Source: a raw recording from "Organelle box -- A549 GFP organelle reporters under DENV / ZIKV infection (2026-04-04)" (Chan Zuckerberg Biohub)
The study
Live A549 human lung adenocarcinoma cells, each well carrying one GFP-tagged organelle marker, were imaged in 3D every 6 h on a spinning-disk confocal, either uninfected or after adding Dengue or Zika virus. The GOLGA2 line was filmed in two wells per condition.

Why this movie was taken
It is one of 18 Zika-condition fields for GOLGA2 (wells B3 and B6), part of a systematic collection and not chosen for what it shows. This field is from well B6. Left: GFP-tagged GOLGA2, a Golgi marker, as a maximum projection that may not span the whole cell depth (gamma 0.7, fixed contrast; brightest parts can saturate). Right: label-free phase reconstructed from brightfield, one plane. 0.352 µm per pixel, so each panel is about 210 µm wide. Five frames, at 0, 6, 12, 18 and 24 h after the first; filming began a few hours after virus was added, exact delay and dose not given. No channel reports which cells are infected. Cells can move, divide or detach unseen between frames. No correction for bleaching, drift or focus was added. Fields of one well may overlap and are not independent replicates.

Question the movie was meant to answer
Do the distribution and brightness of the Golgi marker, or the cells' shape and number, change over 24 h in a Zika-exposed well, and does any change differ from uninfected and Dengue wells?

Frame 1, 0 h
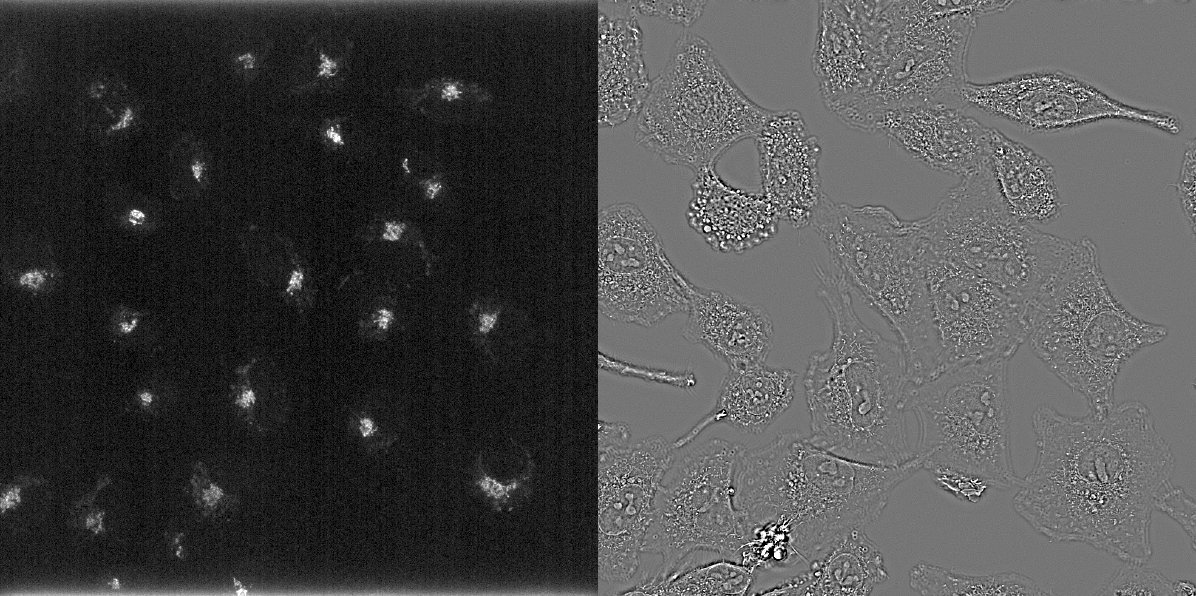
These A549 lung epithelial cells each keep their Golgi as one compact mass, the normal interphase arrangement. GOLGA2 (GM130) is a matrix protein on the cytoplasmic face of the cis-Golgi, where it helps tether cargo vesicles arriving from the ER and supports the linking of stacks into a ribbon. In other work, dynein gathers these stacks along microtubules near the centrosome, and mitosis disperses them.

Zika depends on this pathway: it replicates on ER membranes, its particles bud into the ER, and they mature while passing through the Golgi, where furin cleaves prM in the trans-Golgi network. The experiment asks whether exposure to the virus disturbs Golgi architecture or the cells themselves.

At this first time point most cells hold a bright, knotted GOLGA2 cluster beside the nucleus, in several cells with fainter strands or puncta trailing around it, probably peripheral Golgi elements or ER-to-Golgi intermediates. The largest spread cell has a broader, curved Golgi, so ribbon shape already varies. Most cells are flat and adherent with clear nucleoli, and gaps leave room to spread or divide. One cell is contracted and packed with granules, and a refractile cluster among the lower cells is probably a dying cell or its remains. Neither can be attributed to Zika, because infection is unmarked and filming began after virus addition.

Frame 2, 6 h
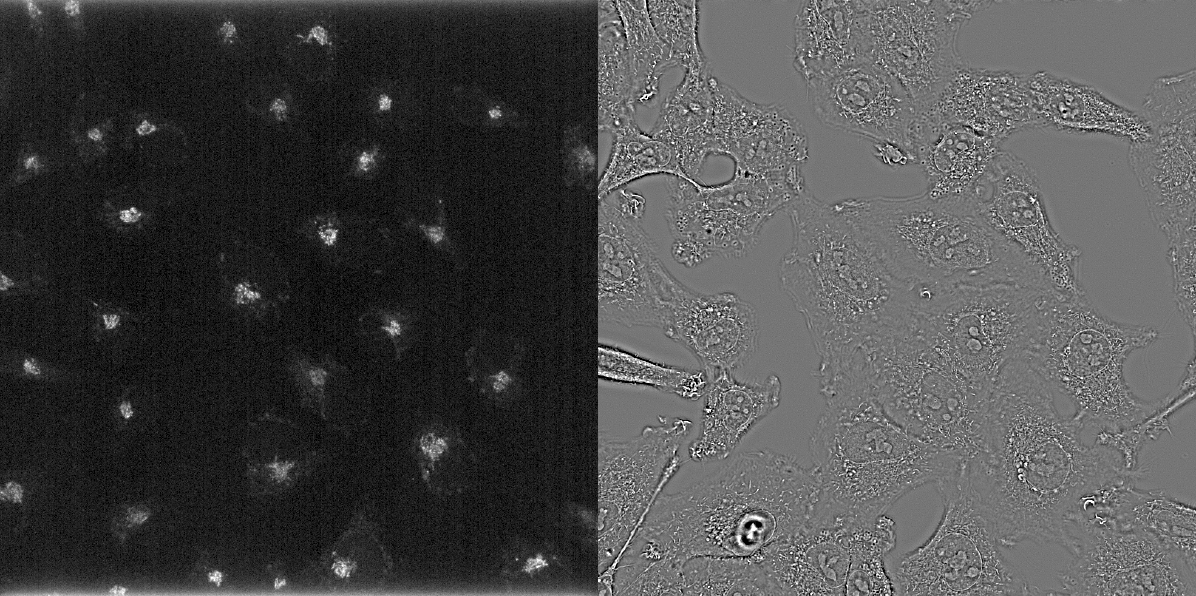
The Golgi stays assembled in interphase form: nearly every cell still gathers GOLGA2 into one compact juxtanuclear mass, and none shows the marker scattered throughout its cytoplasm. A few central cells have a softer, dimmer mass with fine strands radiating from it. That could reflect ribbon remodelling, lower marker level or a Golgi lying partly outside the projected depth, so it is not evidence of virus-induced fragmentation.

The cells meanwhile crawl and spread, so the central group now forms a more continuous sheet. The large cell with the curved Golgi has probably moved inward, its Golgi now more rounded with a tail beside the nucleus, suggesting that ribbon shape follows cell and nuclear movement.

The contracted, granule-packed cell appears to have flattened, if the cell in its place is the same one, which would argue against irreversible death. The refractile cluster is gone; a round, refractile body now lies on or inside a nearby spread cell, possibly engulfed remains.

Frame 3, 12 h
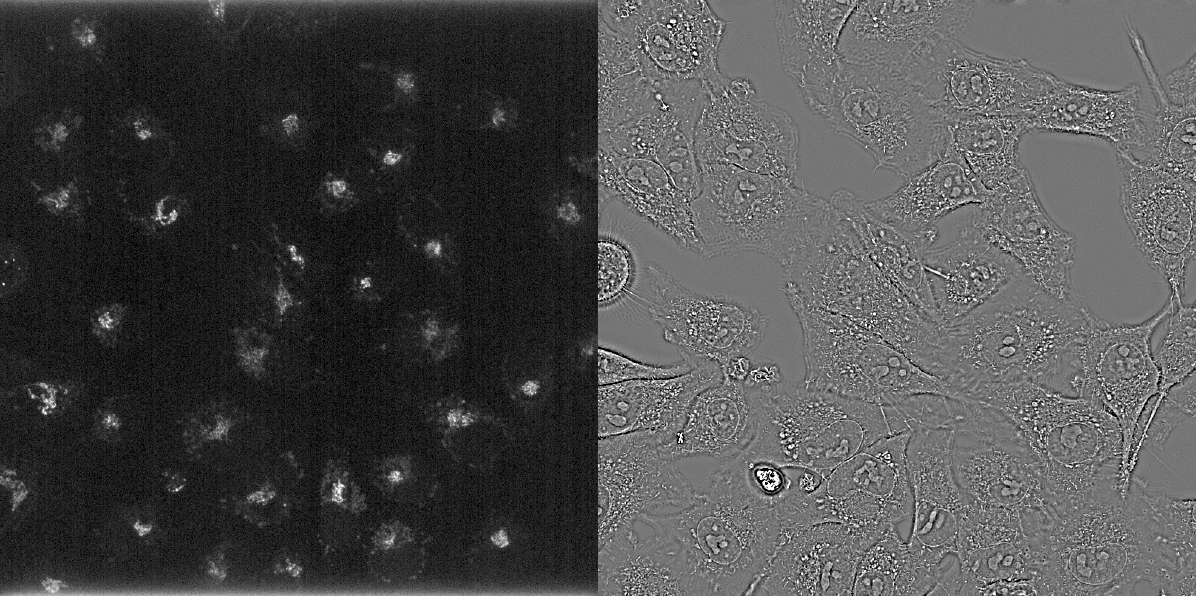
The Golgi loosens in part of the population while staying compact in other cells. Several central and lower cells now spread GOLGA2 into a softer mesh, some with a faint reticular halo partly encircling the nucleus, yet neighbours keep tight, bright knots. Ribbon unlinking, flattening of spreading cells, preparation for division or Zika-induced remodelling could all produce this mix. Without an infection marker or the uninfected wells, none can be singled out.

At the left edge, a cell has rounded up on fine retraction fibres and holds only dim, scattered GOLGA2 puncta. It is probably in mitosis, when the Golgi normally disperses, although no chromosome marker confirms this.

The cells also pack more closely, filling gaps through migration, spreading and probably division; most look flat and intact, with no sign of widespread death. The refractile body, if the same one, now sits at a border between cells and contains small GOLGA2-channel spots, suggesting a dying cell or debris (or autofluorescence) and weakening the earlier engulfment idea.

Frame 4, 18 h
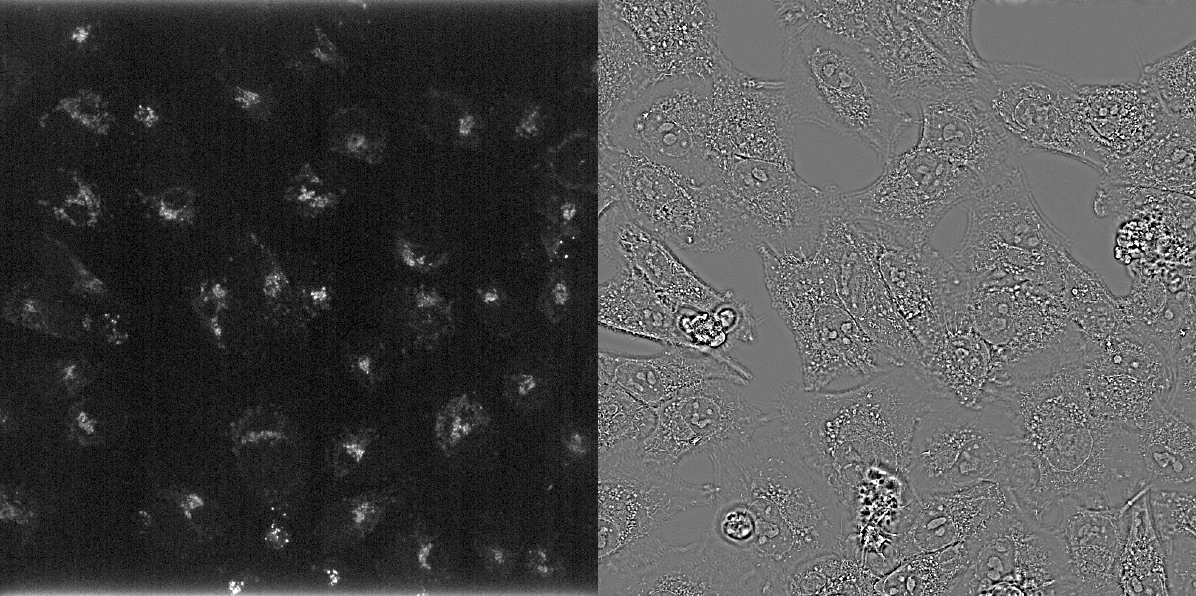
Some cells are now probably dying while most of the sheet survives. Two conspicuous contracted, densely granular cell bodies, one at the right side and one among the lower cells, occupy places where 12 h showed flat cells or open space. A third, blebbed refractile cluster lies on the flat cells near the left edge. All three hold or adjoin bright, separate GOLGA2-channel spots, fitting Golgi breakup as cells collapse; in other work, caspase-2 cleaves several golgins (PMC4635215). Autofluorescent debris could add to these spots. Zika can induce apoptosis in A549 cells, but in one study only RIG-I-deficient cells died over six days of low-dose infection while wild-type cells survived (PMC7349056), so Zika need not be the cause.

Among flat cells the Golgi dims and opens. Typical peak GOLGA2 brightness falls by about one-sixth from 12 h, and some ribbons spread into clumpy strands or an arc around the nucleus while others stay knotted. Two uninfected fields change little over the same interval and keep mostly compact Golgi, so ordinary spreading and crowding are a weaker explanation than stress or infection. The cause stays open, because infection is unmarked.

The rounded left-edge cell is no longer seen. Flat cells now lie nearby, so it may have divided and respread, but detachment or movement out of the field is also possible.

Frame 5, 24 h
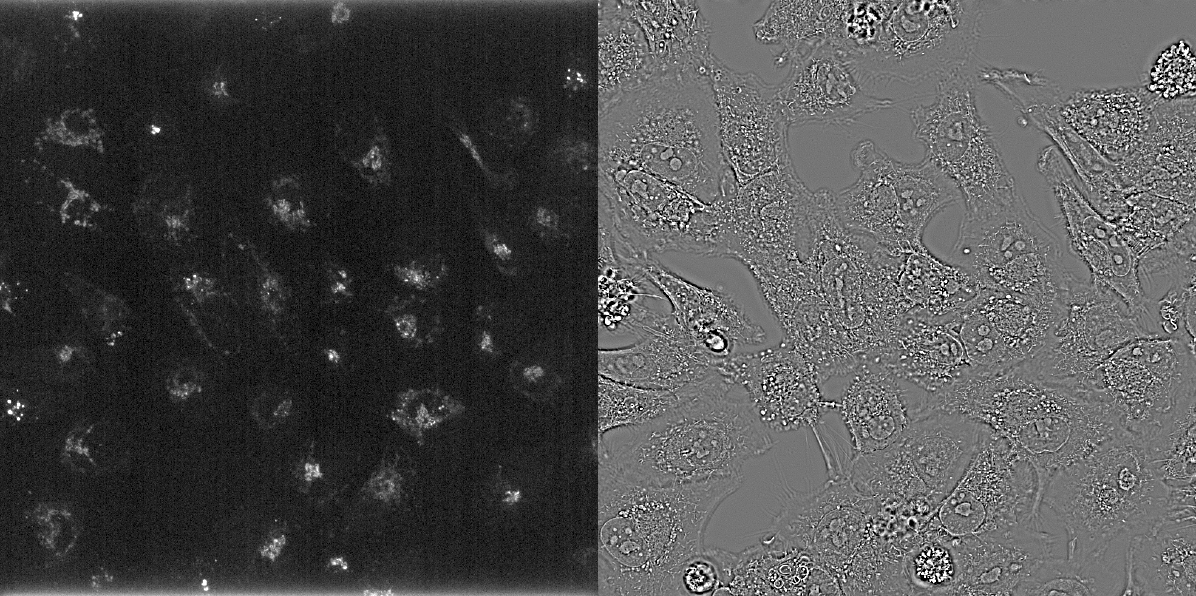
Cell death or severe injury persists, and some surviving cells now retract, though most still hold an assembled Golgi. Dense, granular bodies lie at the left edge, upper-right corner, top edge and among the lower cells. Several coincide with separate bright GOLGA2-channel spots, as expected of collapsing cells or autofluorescent debris. The two conspicuous bodies from 18 h have left their positions: the right one may have moved or detached, while a granular patch near the lower one could be its remains. New deaths cannot therefore be counted reliably.

Among the lower cells the sheet reopens: a gap of roughly 500 µm² now lies where flat cells spread at 18 h. Thin retraction fibres cross its margin, and two contracted, vesicle-filled cells linked by a narrow bridge stand beside it. Retraction explains these better than recent division, though a daughter pair is not excluded; each has its own dim Golgi.

In surviving cells, a spindle-shaped cell stretches its Golgi into a narrow streak, and a large cell spreads strands and puncta around its nucleus yet keeps a dense core, favouring ribbon loosening. Two flat, granular cells go further: one at the left edge holds only a group of separate bright spots, and another has a single tiny, very bright clump where the Golgi was an open ring at 18 h. Either could be early collapse or autofluorescent vesicles.

Over 24 h, Golgi shape varies between cells without uniform fragmentation.

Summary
GOLGA2 marks the cis-Golgi, where cargo arrives from the ER. Zika particles bud into the ER and mature through the Golgi, so infection could plausibly alter its structure. At 0 h, most A549 cells held one compact juxtanuclear Golgi, and gaps separated many cells. By 6 h the cells had spread into a more continuous sheet with the Golgi still assembled. At 12 h some ribbons loosened into meshes or partial arcs while neighbours stayed compact. One rounded cell with dim, scattered puncta was probably mitotic. By 18–24 h the Golgi was dimmer and open shapes were more common, though many cells kept a dense core. A few flat cells at 24 h held only separate spots or one tiny bright clump. The field became more crowded until 18 h through some mix of division, spreading and migration; by 24 h cells had retracted from one part of the sheet. Dense, granular bodies, several with bright GOLGA2-channel spots, suggest that some cells were dying at 18 and 24 h. Most of the sheet survived.

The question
Partly. Within this field the Golgi dims and somewhat loosens: median peak brightness per Golgi falls about 30% over 24 h, while spread area changes only modestly. Golgi counts rise from about 25 to 40 by 18 h, then level off. Two other Zika fields, one from each well, dim by nearly 40%. Two uninfected fields dim by less than 20%, keep mostly compact Golgi, more than double their Golgi count and close nearly all their gaps, with few dense granular bodies. Part of the dimming is therefore shared, perhaps through bleaching or crowding, and the excess fits a Zika-associated change. One Dengue field also gained many dense bodies, but its peak brightness did not fall; it began denser, which limits that comparison. In other work, GM130 staining spread out in Zika- and Dengue-infected cells fixed at 48 h (PMC8648732). So few fields, with infection unmarked and no pre-virus frame, cannot establish that Zika caused the difference, and lower brightness does not prove loss of protein.

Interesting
1. Two neighbouring upper-left cells, probably the same at 18 and 24 h, keep open, clumpy Golgi around the nucleus. If so, persistence argues against brief mitotic dispersal and suggests lasting ribbon remodelling, from spreading, stress or infection. Confidence is moderate. Frequent imaging with a nuclear marker, then viral envelope staining, would test this.

2. Many flat cells look more granular at 24 h, and one at the bottom edge contains clustered, ring-like vesicles. These could be lipid droplets, endolysosomes or swollen ER; Zika causes ER-derived vacuoles in other work (PMC6971992). Texture also rose in one of two uninfected fields as it grew crowded. Confidence is low, as focus alters phase texture. ER, lipid and lysosome dyes in infected and uninfected wells would separate these.

3. Round refractile bodies lie on or within flat cells at 6 and 18 h. Epithelial cells may be engulfing dying neighbours, which could clear or pass on virus. Confidence is low, because the bodies may only rest on top. 3D membrane imaging with a pH-sensitive corpse label would test uptake.

